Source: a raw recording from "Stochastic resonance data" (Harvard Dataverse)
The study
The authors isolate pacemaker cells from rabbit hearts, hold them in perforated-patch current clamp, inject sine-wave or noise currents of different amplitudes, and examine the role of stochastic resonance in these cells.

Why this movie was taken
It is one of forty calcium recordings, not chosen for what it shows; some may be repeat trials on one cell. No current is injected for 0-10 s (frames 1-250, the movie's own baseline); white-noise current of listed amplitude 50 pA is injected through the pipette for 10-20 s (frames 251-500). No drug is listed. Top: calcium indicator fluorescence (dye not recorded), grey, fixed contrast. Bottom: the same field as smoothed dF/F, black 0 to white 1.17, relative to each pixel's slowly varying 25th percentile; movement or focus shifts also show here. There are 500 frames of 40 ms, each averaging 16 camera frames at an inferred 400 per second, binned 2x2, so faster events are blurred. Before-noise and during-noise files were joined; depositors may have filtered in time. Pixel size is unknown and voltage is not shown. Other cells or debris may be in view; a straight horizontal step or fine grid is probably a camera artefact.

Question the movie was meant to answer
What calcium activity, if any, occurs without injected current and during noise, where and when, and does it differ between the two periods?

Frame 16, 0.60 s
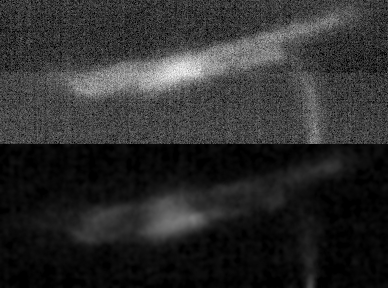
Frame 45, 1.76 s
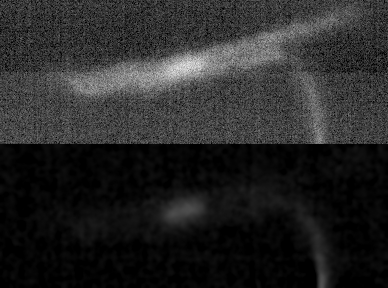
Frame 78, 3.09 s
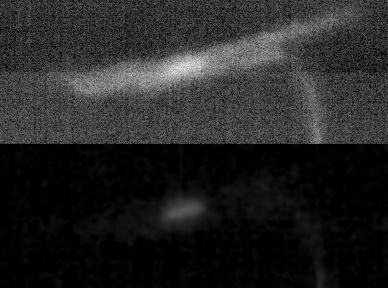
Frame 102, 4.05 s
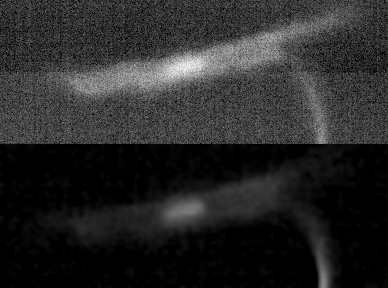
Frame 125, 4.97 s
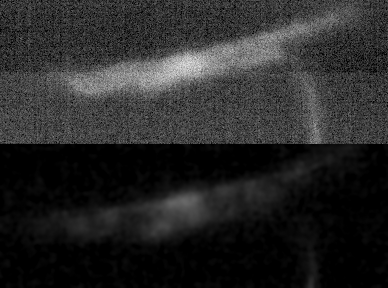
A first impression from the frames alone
Local release before beats is weaker under noise, with one exception after a longer rest. Seen: baseline beats begin with foci reaching a dF/F of about 0.16-0.48 (for example 0.56, 4.97, 6.01 s). Most noise-period beats start broadly with foci of about 0.13 or less (10.54, 13.03, 14.67, 18.60 s). The 13.91-13.95 s release (0.22) is the exception, after a rest of about 0.9 s. Known: late-diastolic release grows as stores refill and ryanodine receptors recover. Inference: current may bring the membrane to threshold before local release matures, shifting initiation from calcium-led to membrane-led. Against shorter rest as the only cause, the 13.03 s beat follows a rest of about 1.0 s yet shows no local release beforehand.

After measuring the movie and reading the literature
Pre-beat calcium rise shrinks during injected noise
In one recording of a rabbit heart-pacemaker cell, the calcium rise that normally precedes each beat was small or absent before most of the 12 beats during random current, including 4 that followed a long pause, but the typical pre-beat rise was not lost in another recording that looks like the same cell.

The test that would settle the cause, release measured against voltage at full camera speed, could not be run: neither is available here. What follows is seen in calcium alone, and clearly in one recording only.

Heart pacemaker cells normally release calcium in local patches shortly before each beat. In recording 604 this warm-up shrinks under noise. Eighty milliseconds before the upstroke, calcium stood at a median of 0.144 above rest in 8 baseline beats and 0.004 in 12 noise beats. The rise lasted 92-174 ms at baseline and 37-80 ms in ten of twelve noise beats. Masks, bleaching and display clipping do not explain it, and simulated 40 ms averaging does not create such a rise. The release at 13.9 s is an exception, but so is the beat at 17.2 s, after a short rest.

Much of this is probably ordinary. Noise shortened the median rest from 0.98 to 0.71 s, so most beats arrive before release would have begun. At -80 ms, noise beats do not differ from undisturbed baseline diastole at the same time since the last peak (p=0.38). Interruption of growing releases by the upstroke is described for spontaneous rabbit cells (PMC3695077).

Interruption may not be all. Further back, at -120 and -160 ms, noise beats fall below that prediction (p=0.027 and 0.002). After 0.85-1.1 s of rest, all 4 noise beats lie below all 5 baseline beats at every offset tried (p=0.016). Against this, local foci overlap between the same groups, and in the last frame before onset the cell mean does not differ. Current may bring the membrane to threshold abruptly, or earlier current may hold release back; neither was tested.

The other recordings do not make it a rule. Of four testable ones, 613 is lower and 638 weakly lower, but their shortfall against rest is no greater than that of their own baseline beats, so I withdraw it as support. 603, which looks like the same cell (correlation 0.96) at the same listed current, shows no median change, and some of its noise beats have very large releases. 614 shows no loss at two frames before onset, and slightly larger foci. Beats within a recording are not independent replicates.

The source paper (PMC13174630) reports larger local releases under noise in dormant cells; the text I read does not measure pre-beat release in firing cells. What remains new is small: four long-rest beats in one recording, worth checking against voltage.

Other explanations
1) Noise also suppresses or delays release, beyond interruption. FOR: 4 of 4 long-rest noise beats below 5 of 5 baseline beats in 604. AGAINST: one recording; no median change in 603. My earlier support from 613 (p=0.042) and 638 (p=0.033) is withdrawn: baseline beats there also fall below their own leave-one-out predictions, and residuals do not differ (p=0.82, 0.16). About 35% as a contributor.
2) Part of the baseline rise is driven by slow depolarisation, so an abrupt upstroke gives it no time. FOR: the rise follows the coming upstroke (baseline beat at 1.42 s has 0.134 at -80 ms after 0.70 s rest). AGAINST: isolated foci with most of the cell dark (frames 14-15, 151). Not separable from 1 without voltage; about 40% as a contributor.
3) Foci squeezed inside one 40 ms frame: likely for some beats (about 50%; 13.03 s beat, local excess 1.74 at a baseline site one frame before onset), but cannot remove a 100 ms rise.
4) One curve of ramp at the upstroke against rest: about 15%; contradicted in 604, with few beats.
5) Clipping, bleaching, drift, mask: under 5%.

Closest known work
Nearest: PMC3695077 (opened by keyword): rabbit SAN cells, 2D camera. Same: diastolic releases grow 'until interrupted by the subsequent AP-induced CaT's upstroke', late ones larger. Differs: spontaneous beats only; there short cycles had earlier, more synchronous release, while 604's short noise cycles have less. Left as new: the same interruption under injected noise, and the low rise in 4 long-rest noise beats of one recording.
PMC13174630 (source, opened): same data set; local release under noise analysed in dormant cells, where events get larger.
PMC4373508 (opened by keyword): review; calcium rises before the upstroke, and whether T-type channels trigger sparks is disputed. No noise.
PMC5612473 and PMC4062511 (abstracts only): guinea-pig release timing and cycle variability.

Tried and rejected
Display clipping: avoided with the grey panel and per-beat minima. Bleaching or drift: steady level, no within-period trend. Mask: four masks agree. 40 ms averaging: simulated sudden upstrokes give 0.0000 at -80 ms at four phases, so averaging cannot create the baseline rise; it can hide foci shorter than a frame. Smaller previous transient: negligible term (t=-0.3), noise term t=-3.6. Sharper upstrokes under noise: not seen. Evidence from 613 and 638 residuals: withdrawn after the leave-one-out control. Post hoc count of beats with less than a third of predicted rise: 13 of 22 noise vs 7 of 35 baseline eligible beats at -80 ms (p=0.004) but pooled over unlike recordings, beats not independent; in 603 the counts are 3/7 vs 1/11 at -80 ms and 4/8 vs 5/10 at -100 ms, so not stable; not used. 603 instead shows wider spread under noise (SD 0.053 to 0.156, p=0.068), suggestive only. First registration of 603 on 604 failed with a software error; repeated, correlation 0.96, which does not prove one cell.

